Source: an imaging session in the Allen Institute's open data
# Serotonin axons in motor cortex switch on with licking for water and fade once it arrives

A thirsty mouse licks at a spout that has not yet given water. In its motor cortex, serotonin axons brighten by about 40% and stay bright while it keeps trying. When water comes they fade, starting just as the tongue reaches its fastest rhythm. In this mouse, the serotonin input followed the attempt to get water, or the movement that goes with it, more closely than the water itself.

The same licking carried a small cost. The spout was driven by a single cortical neuron, and that neuron belonged to a large group of cells that go quiet during licking. By reaching for the reward early, the mouse slightly slowed its arrival.

## The circuit and the task

Serotonin reaches the cortex through thin, branching axons from the raphe nuclei of the brainstem. It can excite or inhibit cortical cells, depending on their receptors. It has been linked to reward, patience, movement and plasticity, and these ideas predict different moments at which the axons should be active.

This head-fixed, eight-month-old male carried a red calcium indicator in cortical neurons and a green one in serotonin axons, introduced by an injection at the position of the dorsal raphe. Both were imaged for 50 minutes in a patch of primary motor cortex half a millimetre wide and 172 µm deep, in layer 2/3. The patch held 209 cell-sized sources with clear activity, most of them probably excitatory neurons. The axons were faint and could be sampled only in scattered pieces, so they are mostly treated as one pooled, approximate signal. Percent changes refer to brightness, an indirect measure of firing.

The task was a brain–computer interface. On each trial the spout withdrew by about 6 mm and a tone sounded. The brightness of one chosen cell, the conditioned neuron, then drove the spout back towards the mouth in nine steps, with a delay of about 0.1 s. If the spout arrived within ten seconds, a lick released water. The tongue could touch the spout from about the fifth step, so the mouse made many dry licks.

The task was made harder twice. The spout typically took 2.4 s to arrive in the first 17 trials and 6.4 s in the next 35, and all of these were rewarded. Of the remaining 200 hard trials, only 101 were.

## What the serotonin axons carry

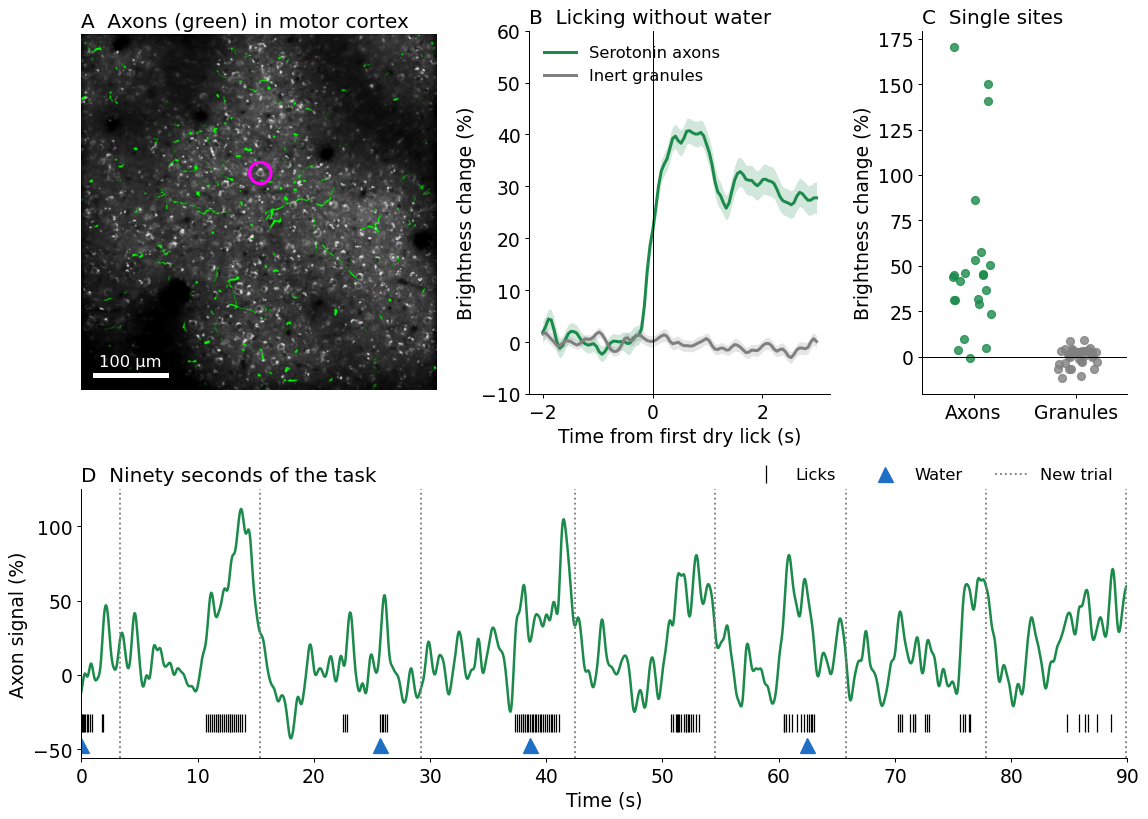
*A: axons among cortical cells, with the conditioned neuron circled. B, C: axons and inert fluorescent granules at the start of dry licking. D: the pooled axon signal over several trials. Shading in all figures is the standard error.*

**The axons switch on with licking, without any reward.** Across 177 bouts of dry licking, the axons brightened by 38% in the first second, where randomly chosen times gave changes within 4%. They rose in 94% of bouts and were halfway to their peak when the tongue first touched the spout. They therefore began before contact, and are more likely driven by the action, or the decision to act, than by touch.

Other events did less. The start of a trial, after a rewarded one, raised the signal by 12%. On 33 trials the spout arrived and the mouse was slow to lick. The axons did not rise at the arrival, but rose by 26% at the lick.

The signal was widespread. Of 23 separate axon sites, 20 brightened reliably and none reliably dimmed. The two halves of the field rose and fell together from second to second (correlation 0.55). These sites could be branches of only a few raphe neurons, but their effect is that the whole patch receives much the same message.

Licking also moves the brain, which could make a thin axon flicker. Indeed, image movement predicted the axon signal better than the recorded licks did (38% against 29% of its variance in held-out trials), and discounting everything shared with movement left a rise of only 8 to 16%. Yet inert fluorescent granules in the same images changed by just 0.2% on average, and a shift of focus should dim some axons as it brightens others. Bouts with little movement gave smaller responses (25% against 45%), but mostly because they held fewer licks. Among bouts that opened with three or more licks, image shifts of 0.4 and 1.5 µm gave 40% and 47%.

The likeliest reading is that the axons are truly active, and that brain movement reports mouth and body effort that the lick sensor misses. They also rose by 10 to 20% during 86 movements with no recorded lick, so the signal may not be specific to licking.

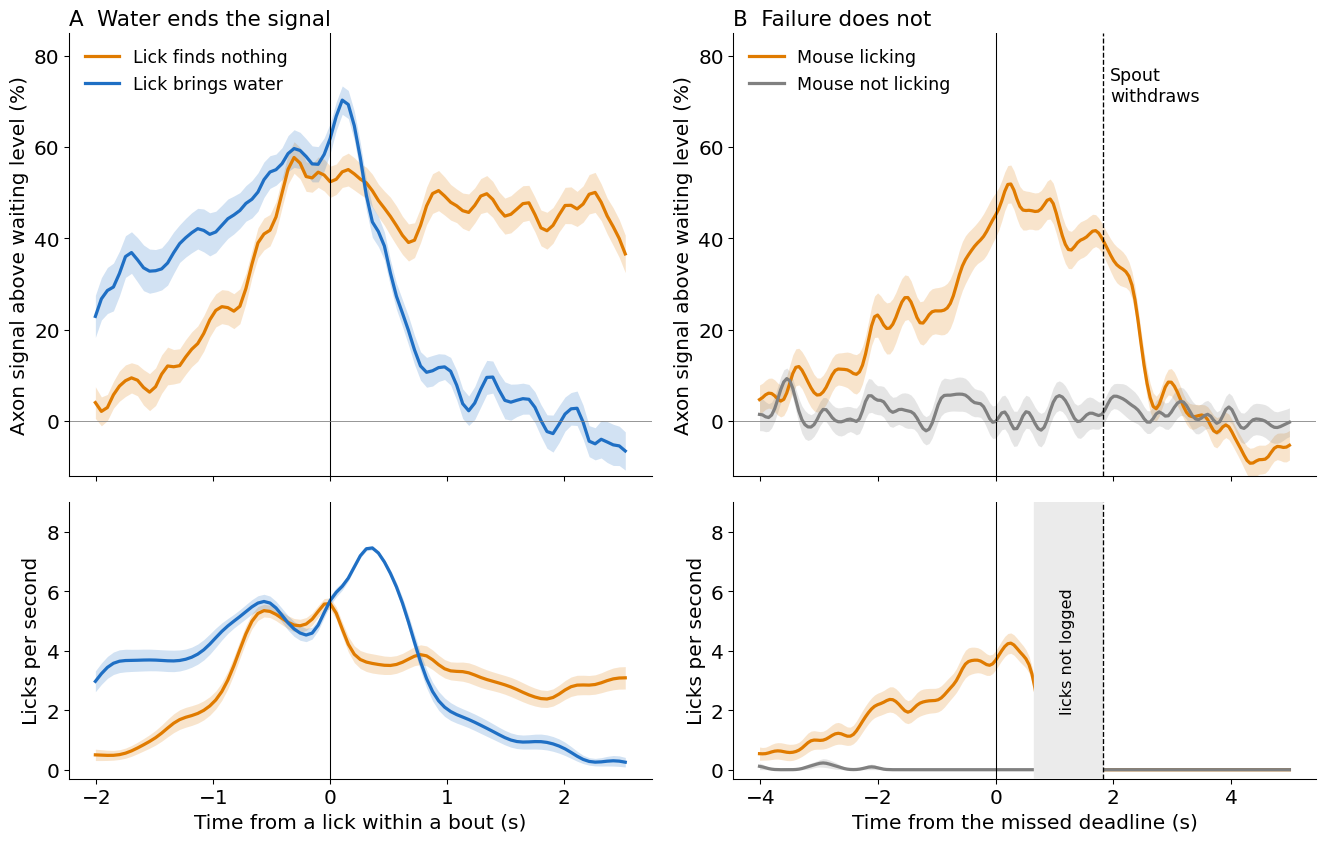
*Axon signal (top) and licking (bottom). A: licks within an ongoing bout that did or did not release water. B: missed trials. The waiting level is the signal about two seconds into a trial.*

**After water, the axons fade before the tongue slows.** On 58 trials between the 18th and the 150th, water came in the middle of a bout. These can be compared with 70 mid-bout licks that found nothing. For a quarter of a second, the axons stood higher after water, at 66% above their waiting level against 52%. About half of this gap reflects the longer licking that preceded water, so any reward response is small.

Then the order reversed. Between 0.3 and 0.6 s after water the mouse licked 7.7 times a second, against 3.5 after a dry lick, yet the axons were already dimmer (36% against 47%). Between one and two seconds they were down to 5%, while after a dry lick they held at 46%. The fall appeared on 57 of the 58 trials and, on average, at all 23 sites. When the very first lick brought water, the axons still rose by about 30% before fading.

A second after water, licking and brain movement had mostly subsided, but this explains only part of the fall. More than half of it remained with movement discounted. On the handful of trials in which the mouse was still licking about four times a second, the axons stood at 14%, against 55% at a similar rate of dry licking. Because calcium signals lag behind spikes, firing probably drops within a few tenths of a second of the water.

One possible mechanism is that a drive to obtain water excites these raphe neurons and is removed when water is sensed. Another is that they follow effort, and that lapping up a drop is a different, easier movement. This session cannot separate the two.

**The axons stay on through failure while the mouse keeps trying.** On 46 missed trials the mouse was licking around the deadline. Over the next two seconds the axons remained 44% above their waiting level. They returned to it within about a second of the spout withdrawing, much as they did when a dry bout ended by itself. On 37 missed trials without licking they stayed flat, at 2%. Most of those came late in the session, but the contrast held among late trials alone (27% against 2%).

So neither elapsed time nor a missed reward was enough to drive the axons, although no signal marked the deadline for the mouse. Their activity began with an attempt and ended when the attempt succeeded, was abandoned or became impossible.

This differs from a well-known result. In freely moving mice, dorsal raphe serotonin neurons fire while the animal waits for sucrose, and their calcium signal lasts about as long as the drinking (Li and colleagues, 2016). Here the axons were low during waiting and faded during drinking. The pattern is closer to the finding that stimulating serotonin neurons makes mice keep working at a depleted reward site (Lottem and colleagues, 2018), although in another study stimulation slightly reduced repeated lever pressing (Taira and colleagues, 2024). Serotonin axons also respond differently in different cortical areas, with stronger responses to the start of running in a frontal motor area than in visual cortex (Yogesh and Keller, 2025). Motor cortex may thus receive an action-related part of the raphe's output.

## What the cortical cells do

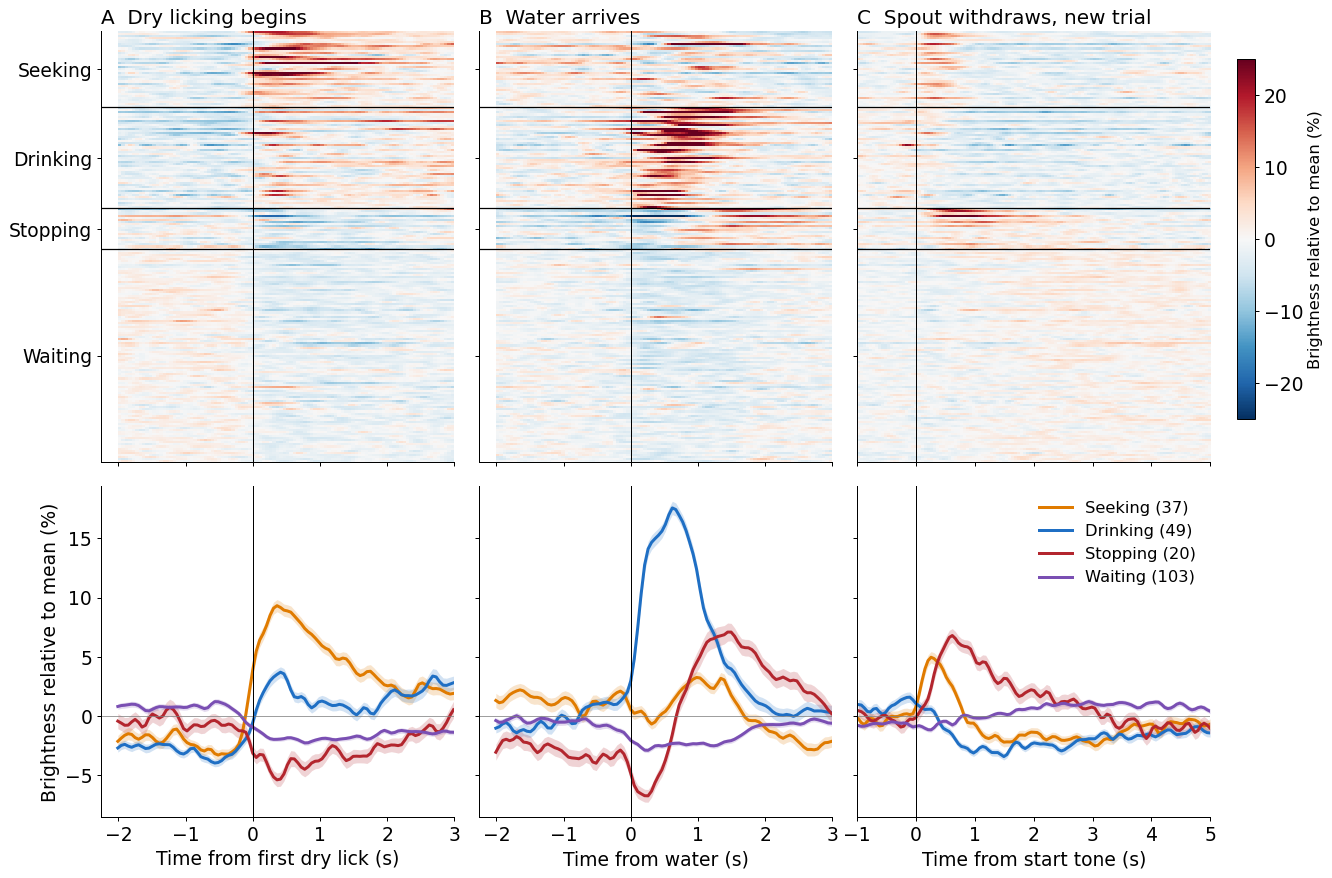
*Average activity of all 209 cells (top, one row each) and of the four groups (bottom).*

**Four intermingled groups divide the trial between them.** At the start of dry licking, 51 cells (24%) became reliably more active and 55 (26%) less active. Sorted by which cells fluctuate together, the population falls into four loose groups, named here for when they are active.

The 37 seeking cells rose with dry licking, peaking within half a second, and also responded briefly at the start of a trial. Like the axons, many preferred a dry lick to a rewarded one. Of the 16 cells in the field with that preference, 15 were seeking cells.

The 49 drinking cells responded modestly to dry licking and strongly to water, peaking 0.6 s after it, when the axons had lost most of their signal. Across the field, 33 cells preferred rewarded licks (about 20 in bouts matched for earlier licking). Their peaks were spread from about 0.3 to 1.3 s after water, in an order that repeated across separate sets of trials. They may follow successive stages of lapping and swallowing.

The 20 stopping cells were suppressed during licking and rose afterwards. They peaked 1.4 s after water, and also rose when a dry bout ended by itself. They responded to the start of a new trial even when no licks had been recorded, so they may mark the end of an episode more generally than the end of a movement.

The 103 waiting cells, half the population, fired sparsely while the spout was on its way and were suppressed by licking. Each was only weakly modulated, but 45 of the 55 suppressed cells belonged here. Their dimming did not come from the surrounding tissue. It was hard to separate from brain movement cell by cell, but the group dimmed in both low-movement and high-movement bouts (1.9% and 2.6%).

Interleaved halves of the recording placed 84% of cells in the same group, and the first and second halves 67%, against about a third by chance. Still, these are tendencies. Two cells in one group had an average correlation of only 0.02, partly because the signals were noisy. The groups formed no map: a cell's nearest neighbour shared its group 32% of the time, against 34% by chance. One guess is that membership depends on a cell's inputs, and that the licking cells recruit local inhibition that holds the waiting cells down.

**The axons side with the licking cells and ignore the conditioned neuron's bursts.** The axon signal correlated positively with the seeking and drinking groups (0.41 and 0.39) and negatively with the waiting and stopping groups (−0.32 and −0.23). With licks, task events and brain movement accounted for, the first three links shrank to 0.19, 0.15 and −0.13, and the last nearly vanished. Neither axons nor cortex clearly led. Serotonin could help suppress the waiting cells, but a common drive to both raphe and cortex would give the same picture.

Nothing suggested that the axons were grading the conditioned neuron's performance. After 131 of its bursts that occurred away from licking, the axons changed by −1%, within noise. The size of their signal at a reward did not predict the neuron's activity on the next trial (correlation −0.01 over 100 rewards). A slower effect on plasticity would not show up in these comparisons.

## The neuron that moved the spout

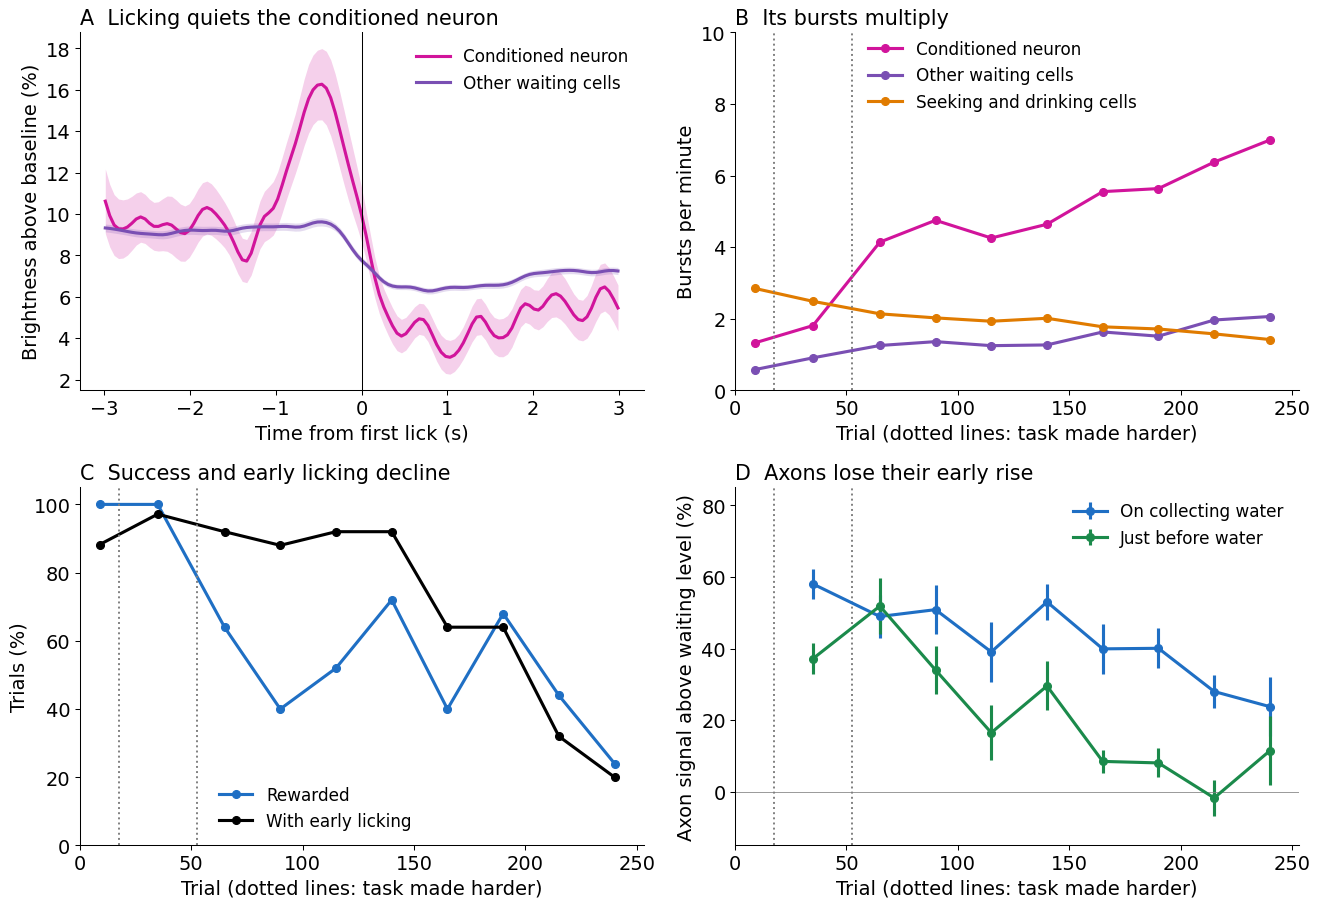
*A: activity around the first lick of a bout. B–D: changes over the session. Bursts are calcium transients that stand clearly above noise. Early licking means licking before the spout has fully arrived.*

**The conditioned neuron is a waiting cell, so licking slows the spout a little.** Its activity peaked about half a second before a bout began, which the other waiting cells barely showed. Probably the neuron moved the spout and the step prompted the lick. In hard trials, 56% of dry bouts began 0.2 to 0.6 s after a step, against 36% by chance. The neuron was no brighter at those steps than at steps the mouse ignored.

Once licking began, the neuron went quiet. It produced 5.8 bursts a minute while the mouse waited and 2.2 while it licked. In hard trials the next step typically took 1.3 s if the mouse was licking and 1.1 s if it was not. The interface had turned an ordinary opposition between two sets of cortical cells into a small cost of licking early.

Success followed this cell and not its group. Over the first six seconds of hard trials it averaged 13% above baseline when the trial succeeded and 8% when it failed. The other waiting cells averaged 9% in both cases.

**The conditioned neuron more than tripled its bursting, and much of its group rose too.** It went from 1.7 bursts a minute in the first 52 trials to 6.1 in the last 102, the largest absolute gain among the 209 cells. Much of the rise followed the second increase in difficulty. It reached 4.5 a minute in trials 53 to 150, while the mouse was still licking early on nine trials in ten. This resembles the rapid, sparse learning reported for this task (Daie and colleagues, 2026, a preprint).

Three things argue for caution. First, 90 of the other 102 waiting cells also became more active, on average from 0.8 to 1.8 bursts a minute, regardless of their distance from the conditioned neuron. Their rise, like the neuron's, held in periods without licking. Seeking and drinking cells fell from 2.6 to 1.6, mostly because the mouse licked less. The whole circuit seems to have shifted towards waiting.

Second, the neuron had been as active in one of two short rest periods before the task. The interface's own readout, which yields higher counts, gave 3.5 and 7.9 bursts a minute at rest, 3.4 early in the task and 8.2 late. Part of the gain could be recovery from suppression during the eager opening trials.

Third, success did not improve. It averaged 56% over the first 150 hard trials and fell to 34% in the last 50. The cause appears to be largely technical. The threshold for moving the spout lay below the neuron's resting brightness, and about 80% of steps in hard trials occurred outside clear bursts. As resting brightness faded by 10%, along with the image background, stepping between bursts slowed from 0.83 to 0.68 a second. The margin was thin, since 48 of the 99 misses ended one step short. The neuron was bursting more while this free assistance weakened.

**When the mouse largely stopped trying early, the axons lost their early rise.** After about half an hour and 108 rewards, behaviour changed. Early licks fell from 9.5 per trial in trials 18 to 150 to 1.5 afterwards. The delay in collecting available water grew from 0.17 s to about a second. The axon signal just before water fell from 36% to 6%. This mainly reflects the missing licks, since earlier trials without such licking had no rise either.

The signal during the licks that collected water fell much less, from 52% to 35%. The axons' resting brightness dropped by about a quarter over the session, which could explain much of that decline. The drinking cells responded almost as strongly as before (18%, then 17%). The slow collection points to satiety or fatigue more than to learned restraint.

## What this adds up to

In this one session, a patch of motor cortex alternated between two broad states. In one, the mouse waited, half the cells fired sparsely and the serotonin axons were low. In the other, the mouse licked, the axons and the seeking cells came on, and the waiting cells were suppressed. Water ended the second state through a short sequence in which the axons faded, the drinking cells peaked and the stopping cells followed.

It is a guess that serotonin here tells the cortex that an attempt is under way and has not yet paid off. No pupil or body measurements were available, so arousal and general effort remain serious rivals. Axonal calcium is also not serotonin release, and nothing was manipulated. The guess does make a prediction: with tongue movements matched on video, an unexpected drop of water should cut the axon signal short, and a withheld drop should prolong it.

